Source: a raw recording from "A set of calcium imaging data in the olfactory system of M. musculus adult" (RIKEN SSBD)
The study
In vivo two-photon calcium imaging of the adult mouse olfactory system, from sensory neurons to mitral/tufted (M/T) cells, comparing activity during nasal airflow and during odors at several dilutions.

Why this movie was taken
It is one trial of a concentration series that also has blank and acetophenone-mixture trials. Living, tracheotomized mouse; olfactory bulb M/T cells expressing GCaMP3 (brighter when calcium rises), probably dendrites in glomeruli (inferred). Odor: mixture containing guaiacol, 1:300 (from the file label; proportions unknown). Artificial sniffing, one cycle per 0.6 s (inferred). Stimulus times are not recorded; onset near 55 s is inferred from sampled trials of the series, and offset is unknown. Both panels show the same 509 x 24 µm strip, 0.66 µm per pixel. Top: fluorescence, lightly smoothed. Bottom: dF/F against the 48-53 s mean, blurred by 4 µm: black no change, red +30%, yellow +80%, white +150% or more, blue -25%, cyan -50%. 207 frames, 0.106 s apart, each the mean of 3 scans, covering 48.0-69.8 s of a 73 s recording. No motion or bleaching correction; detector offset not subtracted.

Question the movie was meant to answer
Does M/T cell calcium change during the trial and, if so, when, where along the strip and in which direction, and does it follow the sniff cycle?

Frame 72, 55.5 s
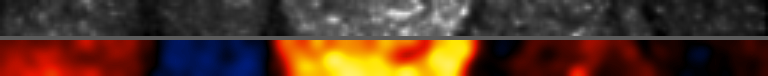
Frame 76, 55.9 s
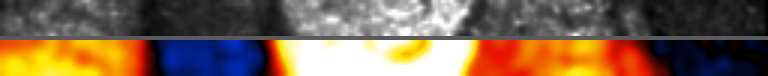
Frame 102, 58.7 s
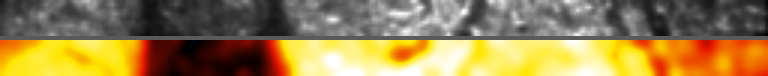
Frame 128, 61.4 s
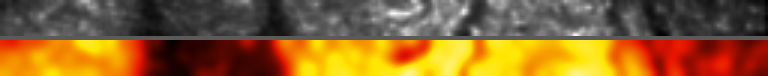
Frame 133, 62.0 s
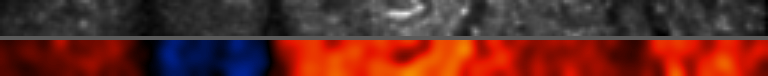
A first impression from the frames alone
Strong middle activity accompanies suppression of its neighbour early, but not during the second wave. Seen: when the middle first rises above +150% (55.9-56.7 s), the adjoining patch sinks to about -10 to -13%. It has regained its level and rhythm by 58.6 s, with the middle still above about +120%. When the middle returns to +128 to +136% at 62.8-64.0 s, the patch keeps an ordinary rhythm of about -8 to +8%. This within-trial comparison argues against suppression set only by the middle's ongoing activity. Inference: it may need the combined drive of several glomeruli, an abrupt onset, or inhibition that has fatigued. It may instead be lost receptor input, caused directly by the odor. The notes give lateral inhibition and lost input similar weight without using this comparison.

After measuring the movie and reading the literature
Neighbour dims early, pulses when the middle returns
In one trial in a mouse's smell-processing region, a patch dimmed and lost about half its sniff rhythm when its neighbour first lit up with an odor, but kept its full rhythm when the neighbour lit up again afterwards; other trials show that the neighbour's brightness alone does not set the patch, and the cause was not tested.

Between two dim gaps lies a patch, probably one glomerulus of mitral/tufted dendrites (inferred), that pulses with each artificial sniff. The main weakness comes first: the key contrast, a strong second wave of the neighbour with the patch unaffected, occurs in 1 of 4 odor trials. In acetophenone 1:300, with a weak second rise, the patch was low instead.

When odor arrives the middle territory brightens about fourfold, and the patch falls to -22% with about half its rhythm. This dip is in 4 of 4 odor trials and not in the blank. After the odor the middle returns to about +212%, while the patch keeps a full rhythm at -5 to -2%. Light from bright neighbours inflates the dim patch. Subtracting the change in the gaps deepens the early dip to -38%, delays level recovery from 58.6 s to about 60 s, and leaves -12 to -10% in the second wave, or -6 to -2% with a gentler correction. The rhythm result survives both. The patch itself moved by at most one enlarged pixel; averaging three scans and blurring cannot create the dip, but they blur its onset.

The two waves were not equal: the display clipped the middle's first peak. At matched middle activity the patch does not differ robustly between waves. The second wave also follows the inferred odor offset, when the left territory is silent. So this trial alone does not rule out suppression graded with the middle.

Other dilutions argue against it better. With the middle near +260%, the patch was +29% in one trial and -20% in another, and the difference persists after correction. In 2 of 2 weaker trials the dip lasts the whole odor, which speaks against a purely onset-bound or generally fatiguing inhibition. In 2 of 2 trials at 1:300 it wanes and the rhythm ends larger than before, so fatigue at that dilution alone remains possible. The raw rise above baseline there largely disappears after correction for scatter, and shrinks after correction for the airflow step in the blank, so added excitation is not shown.

The preferred account, at about even odds, is that the patch follows its own concentration-dependent net input. Glomeruli suppressed by weak and excited by strong odor are known (PMC11908152), and suppressed mitral/tufted calcium usually accompanies suppressed glutamate (PMC8059884). Inhibition from several other glomeruli remains open. Receptor input and interneurons were not imaged, all movies may come from one mouse ('Mouse2'), and the source paper was not found, only its record.

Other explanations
Inhibition needing several active glomeruli, L especially (22%). FOR: L and R1 are high early (+192, +171) and low in the second wave (-12, +31); gap-corrected P is still -21 at 58-59.2 s with L, M and R1 all above +220. AGAINST: Acp 1:300 P is -27 to -17 after odor with L silent.
Onset-dependent or fatiguing inhibition (13%). AGAINST: dip nearly undiminished for the odor in 2 of 2 weak trials with M comparable or larger. FOR: it does wane in 2 of 2 strong trials, so fatigue only at 1:300 is not excluded; M also rose more slowly in the second wave (105 vs 242% per 0.63 s).
Inhibition graded with M alone (10%). FOR: within odor here P vs M r = -0.93 (a check plot), matched M gives similar P in both waves, and a mild corrected dip remains in the second wave. AGAINST: cross-trial mismatch above, and full rhythm in the second wave.
Artefact (5%). Scatter and flow raise P and so work against the dip, patch motion is at most 1 enlarged px, and clipping hides M's first peak; these affect the size and recovery of the dip, not its existence.

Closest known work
Nearest: PMC11908152 (opened, passages): two-photon M/T glomeruli, 92 'DI' glomeruli suppressed at low and excited at high concentration, acetophenone among the odors. Same: the effect of odor on a suppressed glomerulus changes with concentration. Differs: awake mice; no comparison with a neighbour's post-odor wave in the passages read. Left as new: one trial in which a neighbour's after-odor wave leaves the patch's sniff rhythm intact.
PMC8059884 (opened, passages): suppressed M/T calcium usually with suppressed glutamate, no evidence for widespread surround inhibition; but in anesthetized mice calcium suppression was more frequent than glutamate suppression (17 vs 7% of significant responses). No neighbour second wave.
PMC6367436 (opened, passages): strong lateral inhibition from about 5% of stimulated spots, scattered. Optogenetic, spikes.
PMC7335155 (opened, no match; abstract): antagonism in sensory neurons.
PMC4219419 (opened, passages): slow modulation of mitral responses, background.

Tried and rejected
Onset order of P and M: thresholds lie within two frames and coincide with a sniff trough, so cannot be ordered. Sniff period 0.625 s in a check was wrong; 0.597 s used after. Phase-correlation registration failed and was replaced. Within-trial correlations drift with time and differ in sign between trials. Raw overshoot of the patch at 1:300 as proof of excitation: rejected after gap and blank correction. Post-odor P level varies from -27 to +25% between trials, so the preserved rhythm is the better evidence. Gap subtraction may overcorrect, as the gaps lie nearer the bright territories.

